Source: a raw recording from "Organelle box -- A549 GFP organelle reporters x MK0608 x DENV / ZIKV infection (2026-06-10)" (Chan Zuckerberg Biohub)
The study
Live human A549 lung adenocarcinoma cells carrying one GFP organelle marker and one mCherry virus reporter are imaged by spinning-disk confocal, with or without dengue or Zika virus, in MK-0608 (blocks viral genome replication) or its solvent DMSO.

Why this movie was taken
It is one field of uninfected, DMSO-treated well 07, the control for the infected and drug-treated wells. Top left: GFP-G3BP1, a stress-granule marker (maximum projection, perhaps not the cells' whole depth). Top right: label-free phase, one plane. Bottom left: mCherry pAL40, a dengue infection sensor; from general knowledge, not the record, such sensors are anchored in the endoplasmic reticulum and enter the nucleus once cut by viral protease. Bottom right: merge, GFP green, mCherry magenta. There are only 4 frames, at 0, 6, 12 and 18 h after the first; cells can move, divide or detach unseen between them. Scale 0.352 µm per pixel. Fluorescence is reduced in size, at fixed contrast with gamma 0.7; the brightest parts can saturate. Bleaching, drift and focus are uncorrected. Fields of one well may overlap. The field was not chosen for what it shows and may be uneventful.

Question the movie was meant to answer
Without virus or drug, how are G3BP1 and the sensor distributed in the cells, and does either distribution, or the cell layer, change over 18 h?

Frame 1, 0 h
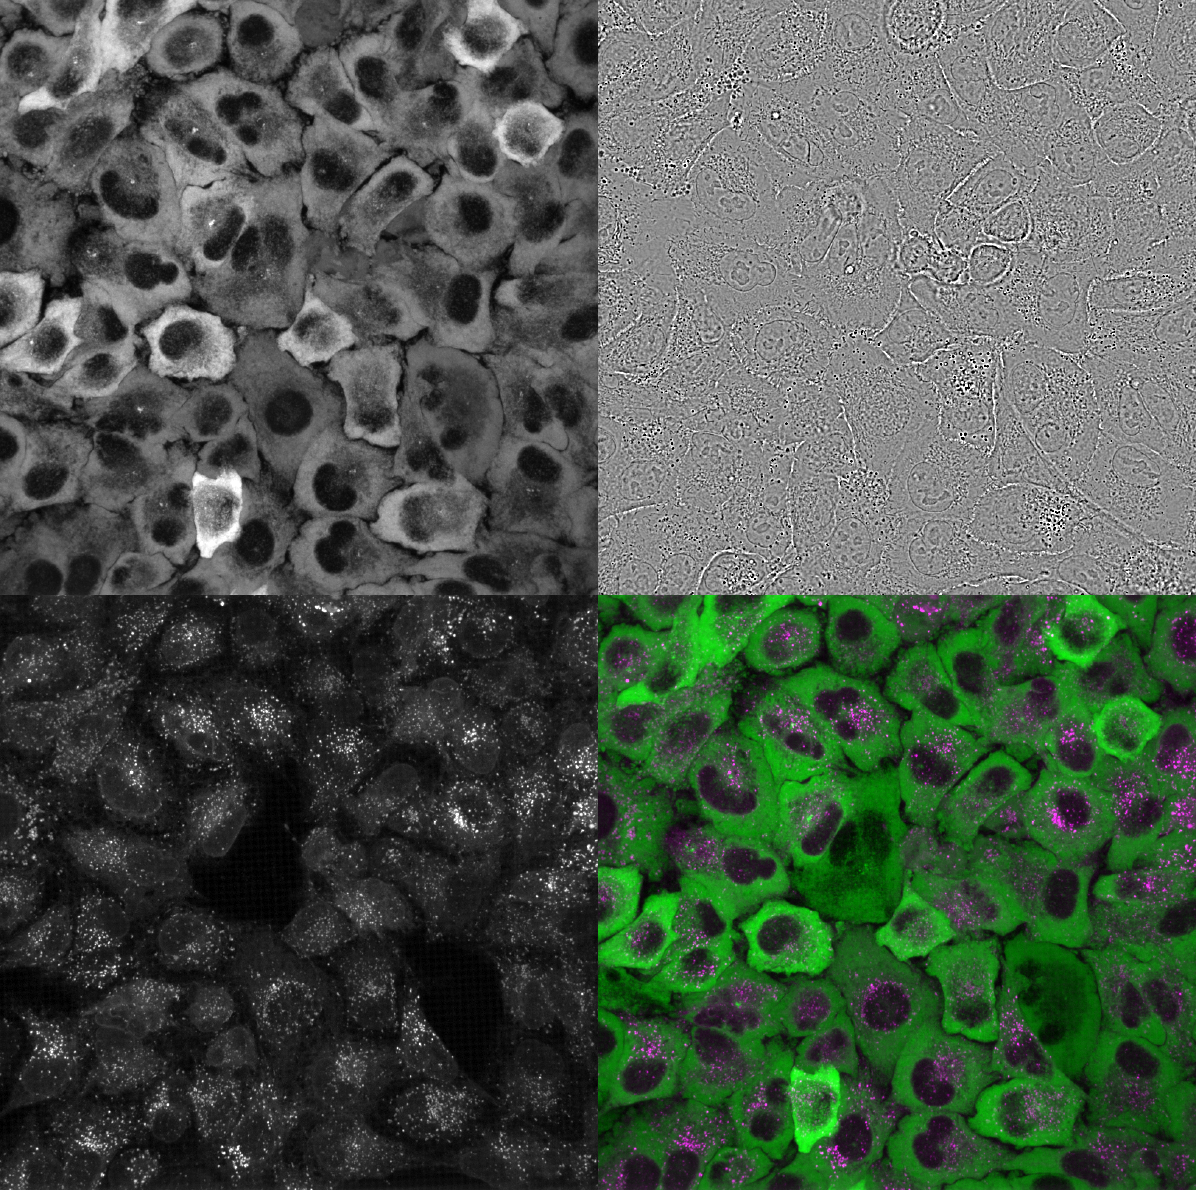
These A549 cells form a nearly confluent epithelial layer in which two sensing systems appear to be at rest. G3BP1 is an RNA-binding protein; in stressed cells generally, stalled translation releases mRNA from ribosomes, and G3BP1 condenses with it into stress granules. Here GFP-G3BP1 is spread through the cytoplasm and largely excluded from the round, kidney-shaped or lobed nuclei, as expected while translation continues. Several cells hold one or two small bright specks, usually tucked beside the nucleus, too sparse to suggest a layer-wide stress response. Some smaller, compact cells are much brighter, probably because they express more reporter or are thicker.

The pAL40 sensor should stay anchored outside the nucleus unless viral protease cuts it, as in a published ER-anchored dengue reporter [PMC9640912]. It shows a faint haze about as strong over nuclei as beside them, a thin brighter rim around many nuclei, and many puncta, often clustered beside the nucleus. The rim fits sensor in the nuclear envelope, which is continuous with the ER; the haze over nuclei probably includes ER above and below them, and no nucleus is strongly filled. The puncta may be lysosomes, where acid- and protease-resistant mCherry can accumulate [PMC10085801], but no marker here tests that. Two large cells with irregular or multiple nuclei have G3BP1 but almost no sensor, so they probably lost or silenced that transgene.

Phase shows mostly spread, adherent cells. One rounded cell at the upper edge has uniform G3BP1 and no nuclear shadow, so it is probably in mitosis; the other rounded bodies could be dividing, dying or loosely attached.

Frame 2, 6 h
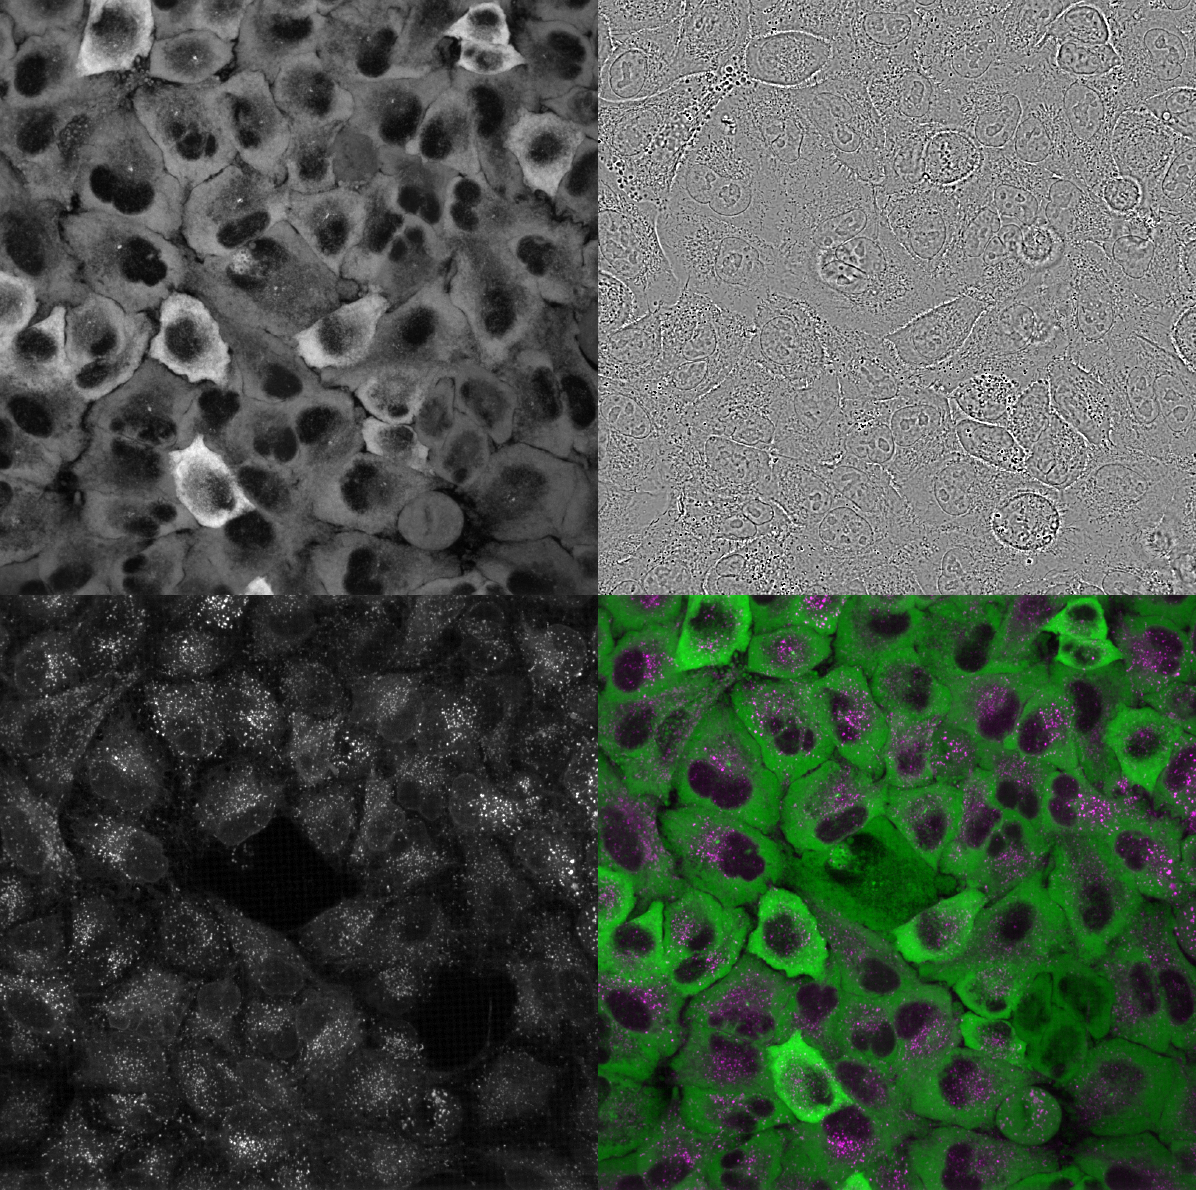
The layer keeps proliferating while both reporters stay at baseline. One cell near the lower edge is caught in mitosis: it has rounded up, and G3BP1 fills it evenly because the nuclear envelope has broken down, apart from a thin central band that is probably the metaphase plate seen edge-on. Sensor puncta are also cleared from that band, as organelles are from the chromosomes. A second rounded cell, in the upper half, likewise has even G3BP1 and a dark central line in phase, so it is probably dividing too.

The large multinucleate, sensor-poor cell on the right has been replaced by about three smaller cells, also nearly sensor-free. Since they share its rare lack of sensor, they are probably its daughters from a multipolar division, though the division itself fell between frames. Two bright G3BP1 pairs may likewise be sister cells.

Elsewhere, G3BP1 remains diffuse with sparse specks, no more numerous than at 0 h. The sensor still forms puncta, nuclear rims and a haze as strong over nuclei as beside them, so neither a layer-wide stress response nor sensor cleavage is evident. The puncta are about 13% dimmer on average, while the haze has not fallen. The other sensor-poor cell now has a grainy G3BP1 patch beside its nucleus, coinciding with a rounded body in phase; this could be an overlying or engulfed cell fragment rather than stress granules.

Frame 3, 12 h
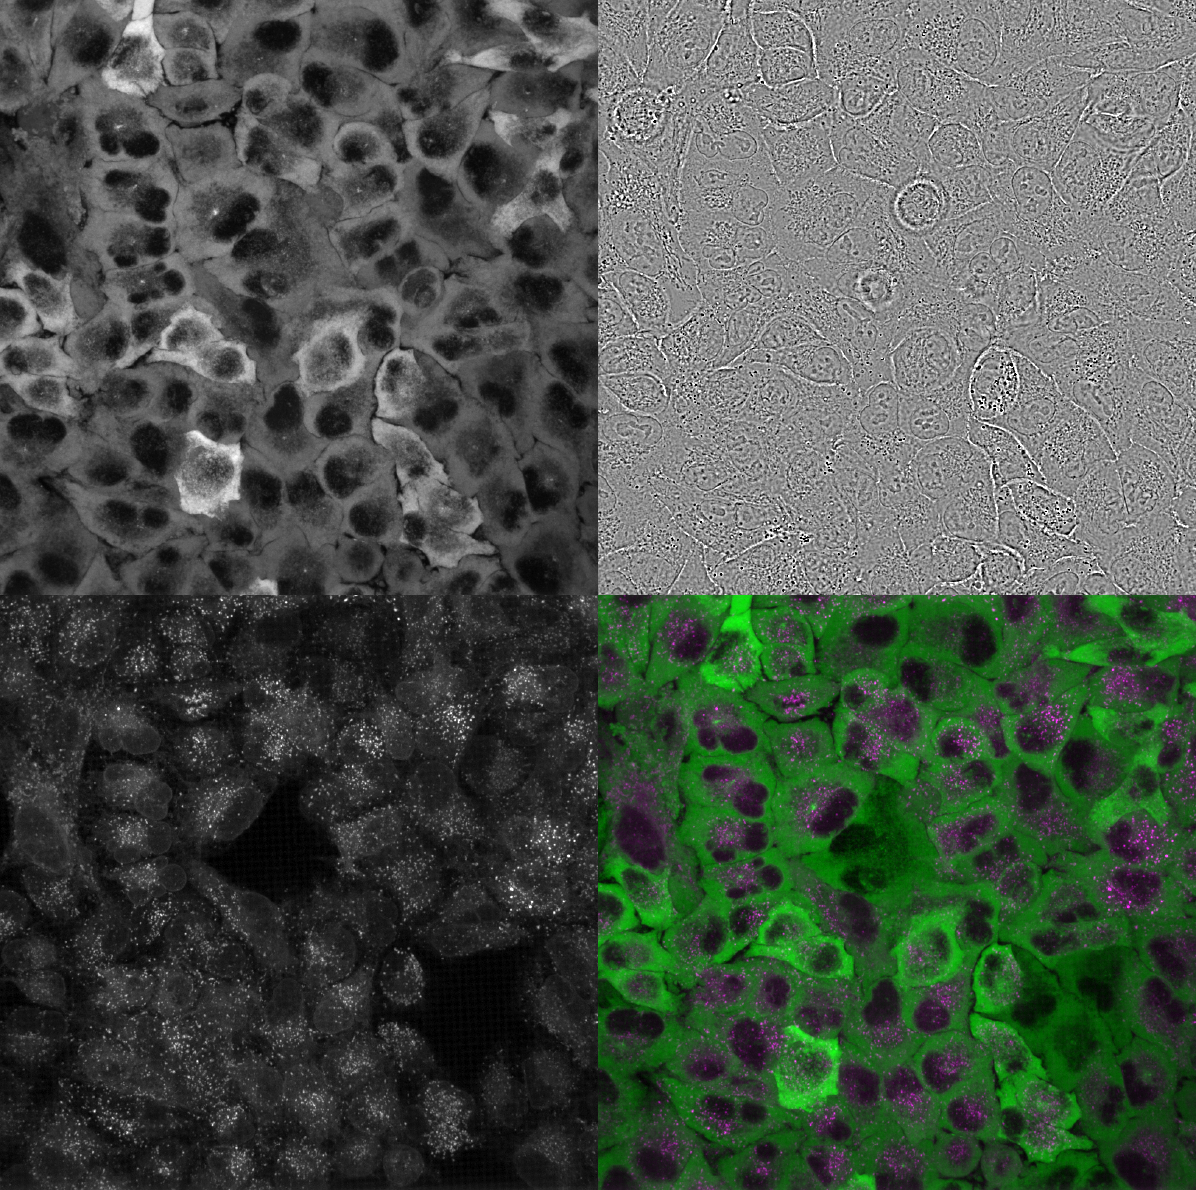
The layer keeps adding and rearranging cells while both reporters stay at rest. At upper left, where two or three large cells with lobed nuclei lay at 6 h, a stack of about four smaller cells now sits, most with lobed or multiple nuclei. They are probably products of divisions missed between frames, and the odd nuclear shapes seem to persist in them. The lone high-G3BP1 cell left of centre now appears as two adjoining, equally bright cells, most likely sisters. The metaphase cell is gone; two small, rounded cells near its former site may be its daughters, but the gap prevents firm tracking.

The sensor-poor group on the right has spread from compact cells into a broader, flatter patch, roughly half again as large, as cells commonly do when they re-adhere after mitosis, and its continued lack of sensor suggests a heritable loss. The left sensor-poor patch has instead shrunk by about a quarter as sensor-bearing neighbours move over or against it.

In that left cell the bright G3BP1 grains have gone, although a rounded phase body remains, and G3BP1 shows a small round body within a dark pocket there. This fits an engulfed or overlying cell or fragment that is degrading or shifting, but resolved granules are not excluded.

Elsewhere G3BP1 is still diffuse with isolated specks. One beside a nucleus next to that cell has been present since 0 h, perhaps a stable aggregate. The sensor keeps its nuclear rims, even haze and somewhat dimmer puncta, with no nuclear filling, giving no sign of cleavage.

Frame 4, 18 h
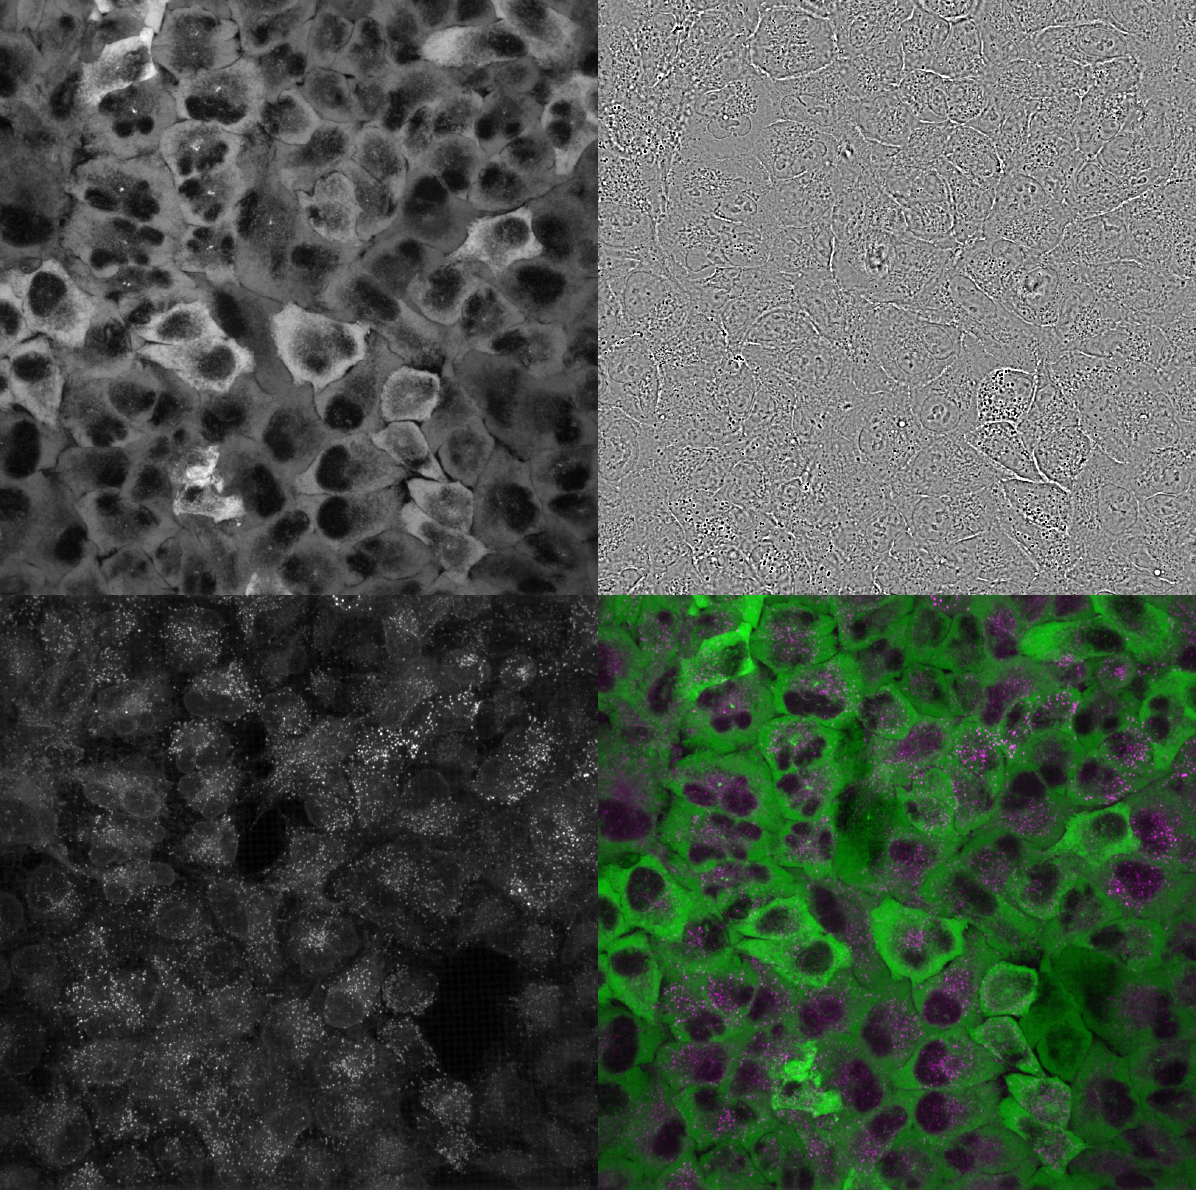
The layer has become denser while both reporters stay at baseline. By a rough count it now holds at least half again as many cells as at 0 h. A second stack of small cells with lobed or multiple nuclei has appeared beside the first at upper left, so division probably continues, and a rounded cell with uniform G3BP1 at the upper edge may be in mitosis.

The brightest G3BP1 cell at lower left, compact and smooth-edged at 12 h, is now two ragged, very bright pieces. They could be daughters of an unseen division, but their torn outline fits a collapsing or fragmenting cell at least as well. The central high-G3BP1 cell has spread into a broader polygon, and the bright cells to its right now sit as a chain of separate, compact cells.

Both sensor-poor areas are smaller than at 12 h: the left one is mostly covered by sensor-bearing neighbours, while the right one is back near its 0 h size. Crowding, migration and overlap are more likely causes than recovered expression.

Many cells at upper left carry one or two G3BP1 specks beside the nucleus. Such specks have been there since 0 h, and their number across the field shows no sustained rise. One per cell at the same perinuclear site looks more like a stable aggregate than stress granules, though no marker settles this.

The sensor haze is still as strong over nuclei as beside them, without filling. Its puncta are about a quarter dimmer than at 0 h while the haze has risen slightly, so uniform bleaching alone does not explain the fading; long-lived vesicle contents may be bleaching or being shared among more cells while new sensor is made. Across the four time points, neither layer-wide G3BP1 condensation nor sensor cleavage appears.

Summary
These A549 cells carry two reporters that should respond by relocating. G3BP1 condenses with untranslated mRNA when translation stalls, and pAL40 should enter the nucleus when viral protease cuts it. Without virus or drug, both stayed in what looks like their resting state while the epithelial layer kept changing. At 0 h, G3BP1 was diffuse in the cytoplasm, and the sensor formed puncta, thin nuclear rims and a faint haze about as strong over nuclei as beside them. At 6 h, two cells were rounded in probable mitosis, with G3BP1 throughout them, and a group of smaller cells had replaced a large sensor-poor cell. By 12 h, a lone high-G3BP1 cell had become an adjoining pair, a stack of small cells with lobed nuclei had appeared at upper left, and the right-hand sensor-poor group had flattened. By 18 h, the field held at least half again as many cells as at 0 h by a rough count, neighbours covered most of the left sensor-poor area, and the brightest G3BP1 cell was ragged, possibly dying. Proliferation is therefore likely, although no division was followed from start to finish.

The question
The movie answers this partly. All four frames show G3BP1 diffuse and largely excluded from interphase nuclei, with only sparse specks whose number shows no sustained rise. The sensor stays in puncta, rims and haze, with a nucleus-to-cytoplasm haze ratio near 1 at every time. That is a meaningful negative: in a dengue-infected DMSO field of the same dataset the same ratio rose from about 1 to more than 10 by 12 h, and bright G3BP1 granules filled many cells by 18 h. Local or gradual changes were a grainy G3BP1 patch at 6 h and a steady dimming of sensor puncta, by about a quarter, also seen in two other fields of this well. The haze did not dim, so long-lived vesicle contents may be bleaching or being diluted by division. The layer did change: cells rearranged, became denser, probably divided, and one may have fragmented (18 h). Small granules could be lost at this image size, brief stress could fall within a 6 h gap, and uncorrected bleaching makes small intensity changes unreliable. One field cannot represent the well.

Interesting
Sensor-poor cells keep G3BP1 but lack pAL40 through all four frames, including the smaller cells that replaced one large cell at 6 h. This suggests heritable loss or silencing of the transgene (fairly confident), and such cells would be missed when scoring infection. Sorting and regrowing them, then measuring transgene copies and transcripts, would separate loss from silencing.

Many cells have lobed or multiple nuclei, including the smaller, probably newly divided cells at upper left, and many hold a perinuclear G3BP1 speck from 0 h onward. Failed or abnormal mitosis could explain the nuclei (moderate confidence); the specks could be aggregates near the centrosome, which is a guess. Imaging DNA every few minutes would test the first; a centrosome marker, and TIA1 staining with cycloheximide, which dissolves stress granules, the second.

A rounded phase body lies over, within or beside the left-hand sensor-poor cell in every frame, perhaps not the same one, with G3BP1 grains there at 6 h and a round body in a dark pocket at 12 h. It could be an overlying or engulfed neighbour (low confidence); tumour cells can engulf live neighbours by entosis [PMC9816111]. Membrane and LAMP1 labelling in z-stacks would distinguish these.

